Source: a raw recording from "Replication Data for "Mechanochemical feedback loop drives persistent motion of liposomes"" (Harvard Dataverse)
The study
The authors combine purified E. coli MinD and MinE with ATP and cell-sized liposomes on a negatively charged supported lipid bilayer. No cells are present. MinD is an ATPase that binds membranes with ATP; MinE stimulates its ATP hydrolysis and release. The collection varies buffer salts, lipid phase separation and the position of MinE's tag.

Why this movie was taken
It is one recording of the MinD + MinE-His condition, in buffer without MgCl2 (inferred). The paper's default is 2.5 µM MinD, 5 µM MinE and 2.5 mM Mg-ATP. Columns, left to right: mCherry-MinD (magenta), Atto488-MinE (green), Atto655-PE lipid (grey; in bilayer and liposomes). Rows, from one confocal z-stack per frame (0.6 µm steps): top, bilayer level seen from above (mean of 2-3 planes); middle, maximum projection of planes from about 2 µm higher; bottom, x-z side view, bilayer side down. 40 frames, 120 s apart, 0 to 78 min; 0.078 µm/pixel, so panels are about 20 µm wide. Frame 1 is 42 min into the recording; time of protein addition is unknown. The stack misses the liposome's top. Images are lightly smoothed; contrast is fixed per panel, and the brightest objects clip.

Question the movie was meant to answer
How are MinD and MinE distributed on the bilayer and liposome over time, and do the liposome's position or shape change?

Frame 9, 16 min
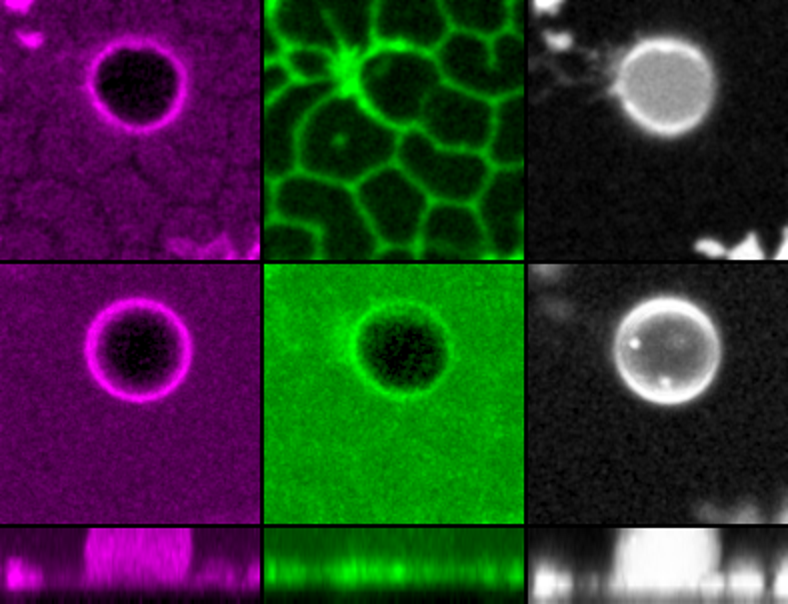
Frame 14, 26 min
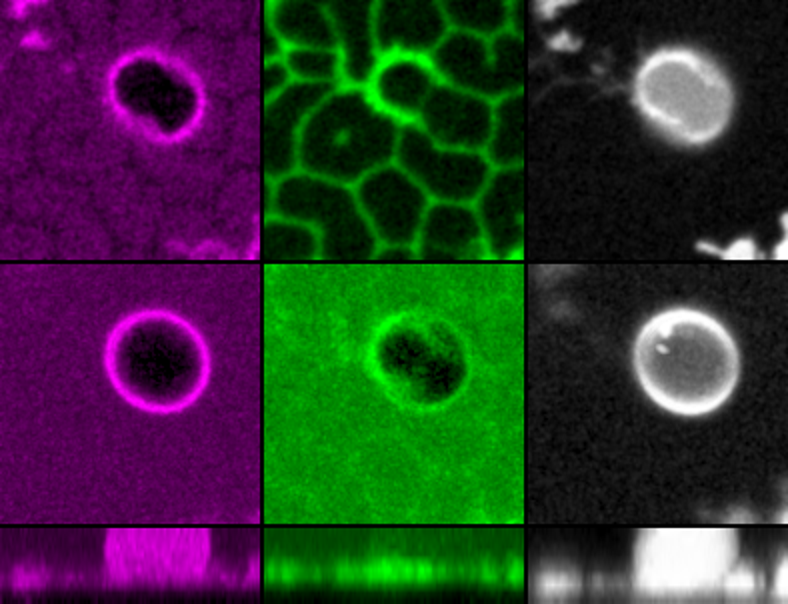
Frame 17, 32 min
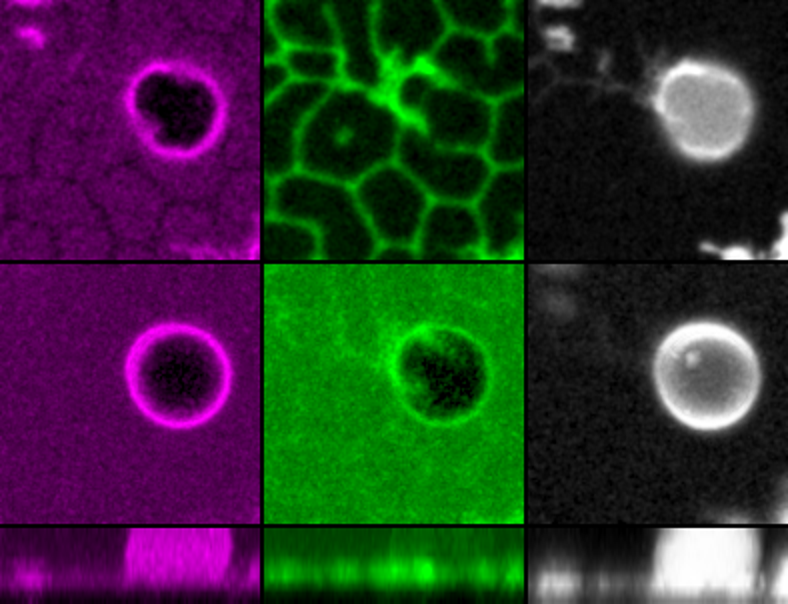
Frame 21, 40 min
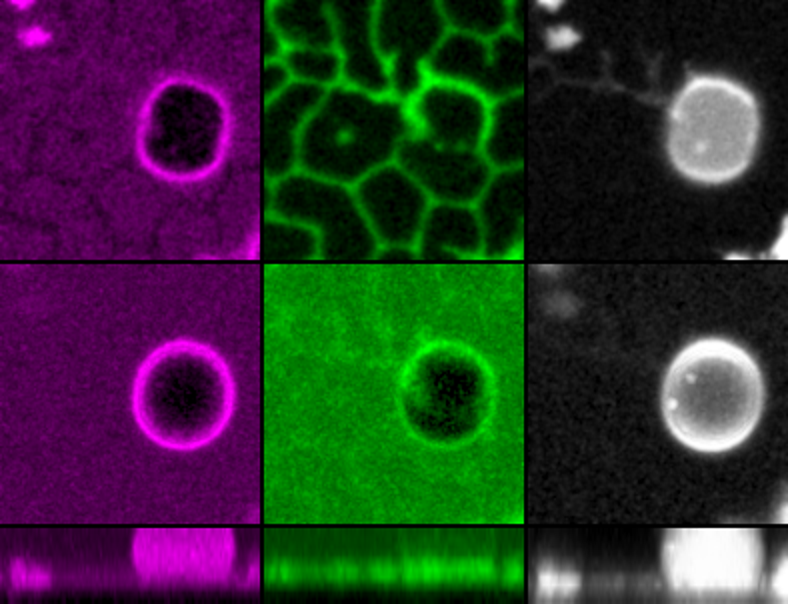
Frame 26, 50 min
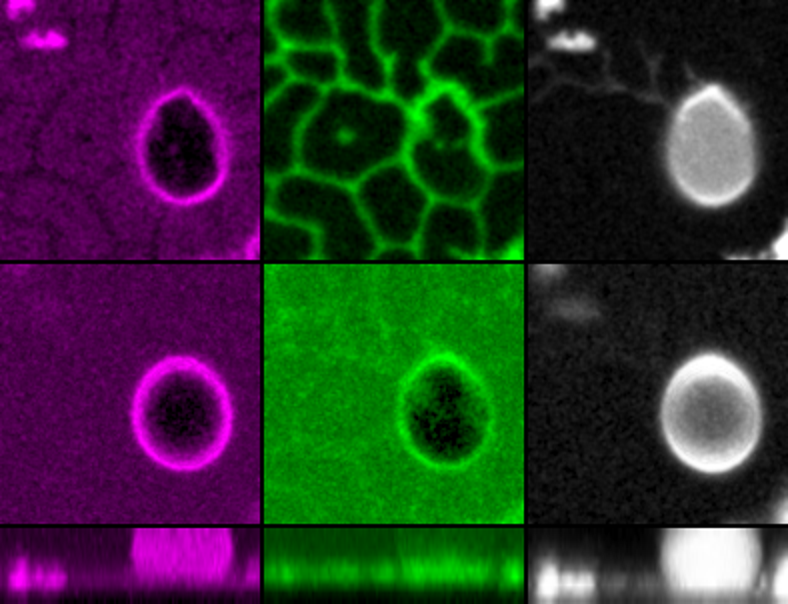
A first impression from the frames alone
Inchworm-like cycle: stretch while slow, then rear release and hub re-formation one mesh compartment further on. Seen: the liposome slows and its base becomes two-lobed (20-26 min), then speeds up and rounds as the rear MinE ring collapses into a hub (26-36 min). It then slows and stretches into a teardrop (40-50 min), and its tail retracts as MinE regathers into a new hub (50-60 min). The hub does not glide with the liposome: it dissolves and re-forms at successive sites (about 16, 34 and 60 min). Inference: transport may be gated by crossing mesh lines, with strain stored and released at each compartment, so mesh spacing would set step length. Only about two cycles are seen and they differ in shape.

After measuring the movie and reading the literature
Liposome stalls, contracts its base, then slips free
One liposome driven by two bacterial proteins slowed, stretched and moved on once, not in repeated mesh-sized steps; in three related movies, all seven large shifts came after the liposome's footprint had slowly shrunk, but the cause was not tested.

The test the mesh-gating idea most needs, changing mesh spacing alone, cannot be run on these data. The proxy that can be run, MinE just ahead of the front against speed, found no relation (r=-0.02, p=0.94). The claim that mesh compartments set the step is therefore not supported.

What is seen in the main movie is one cycle in one liposome. It slows from about 0.36 to 0.15 um/min, its base narrows and lengthens to an aspect ratio of 1.24, and it then rounds to 1.07 as speed reaches 0.38 um/min. Over 24-34 min the MinE ring under its rear closes into a hub. The stretch peaks during acceleration, and footprint area changes only about 10%. The second phase is different: the path turns, the base elongates to 1.40, a small tail retracts at 52-54 min, and the liposome stays elongated and stops. Lagged speed-shape correlation is no better than chance (p=0.47). Drift, duplicate frames and threshold choice do not produce the first cycle; only 40 time points of a longer recording are shown, so earlier or later cycles are unknown.

A stronger, related motif appears in three other movies, probably from one acquisition with different salts. Large shifts were picked by displacement alone. All 7 of 7 came after the lipid footprint had shrunk and before it regrew (p=0.023, 0.003 and 0.002 for shrinkage per liposome). In 13981 the MinE cluster stays in place while the MinD ring opens to one side. The motif is not endless: a last contraction in ED-Fig-4 ends without release and the 15944 liposome stalls for the rest of its movie.

Could the imaging produce it? Area and position share one mask, and the plane or projection of these movies is unknown, so a liposome settling into the plane would exaggerate the jump. Mesh contrast and large stationary objects stay nearly level around 6 of 7 releases, while contrast rises around the third in ED-Fig-4. A simple focus jump is thus unlikely, but tilt remains possible.

That MinE pins or squeezes the contact is inference; adhesion, strain and force were not measured. The nearest paper opened, PMC7986748, shows MinDE doing work on adhering membranes. What is left is whole-liposome displacement after footprint contraction, and the unread source paper may already describe it. Next: footprint and speed in full z-stacks of many liposomes, at several mesh spacings.

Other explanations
1. Mesh-gated inchworm, compartment sets step (about 5%). Its decisive test, changing mesh spacing under otherwise equal conditions, cannot be run here. The line-crossing proxy came out against it (r=-0.02 ahead of the front). Path between speed minima is about 6 um, hubs 3.3 um apart, mesh about 4.5 um; shifts of 5.1-6.8 um (ED-Fig-4) and 2.9-3.9 um per 10 min (13981) occur over meshes both measured near 3 um, though roughly. For: hub spacing and mesh are of the same order.
2. Unrelated speed and shape fluctuations in the main movie (about 25% there). For: p=0.47, one cycle. Against: ring closure coincides with re-acceleration.
3. Turning, debris or the lower-right aggregate explain the second elongation and stall (about 60% for that phase). For: turn and elongation coincide at 36-50 min. No test of contact with the aggregate was made.
4. Focus or plane change mimics shrink-and-jump (about 15% for the related movies). Against: mesh contrast is nearly level around 6 of 7 releases and large stationary lipid objects change little. For: contrast rises 0.33 -> 0.40 around the third ED-Fig-4 release, some small objects vary, and the plane or projection is unknown, so a liposome tilting or settling into the plane would exaggerate the jump.

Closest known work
PMC7986748 (opened, passages read), the nearest paper opened: MinDE oscillations reversibly deform membranes on a bilayer and promote spreading, with adhesion frustrating relaxation. Same: MinDE does mechanical work on adhering membrane. Left as new: whole-liposome displacement following footprint contraction, over a near-static MinE mesh.
Source Nature Physics 2023 paper (no PMC id found; not opened): same data and motion, so even this remainder may be in it.
PMC12931262 (opened, but my keywords returned no passage; abstract): vesicle stick-slip driven by an encapsulated magnetic particle; same kind of motion, different drive.
PMC12080341 (abstract only): vesicles move up ligand gradients; adhesion-driven, no Min.
PMC6823393 (abstract only): Min proteins made inside liposomes deform them; no crawling described.

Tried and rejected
Speed against front MinE, rear MinE, AR and base area with phase-randomised nulls: none significant; lagged AR: not significant. Thresholded compartments were too intermittent for an area curve. Mesh spacing estimates are rough. 3364-1: speed 0.12-0.67 um/min, AR 1.03-1.18, but no usable bilayer. Automatic tracks of 13981 and 15944 in a check caught captions or other blobs and were replaced. One 15944 contraction listed by the run-finder (38-71 min, 14->15) spans growth as well as shrinkage; its pre-release fall is 17->10.

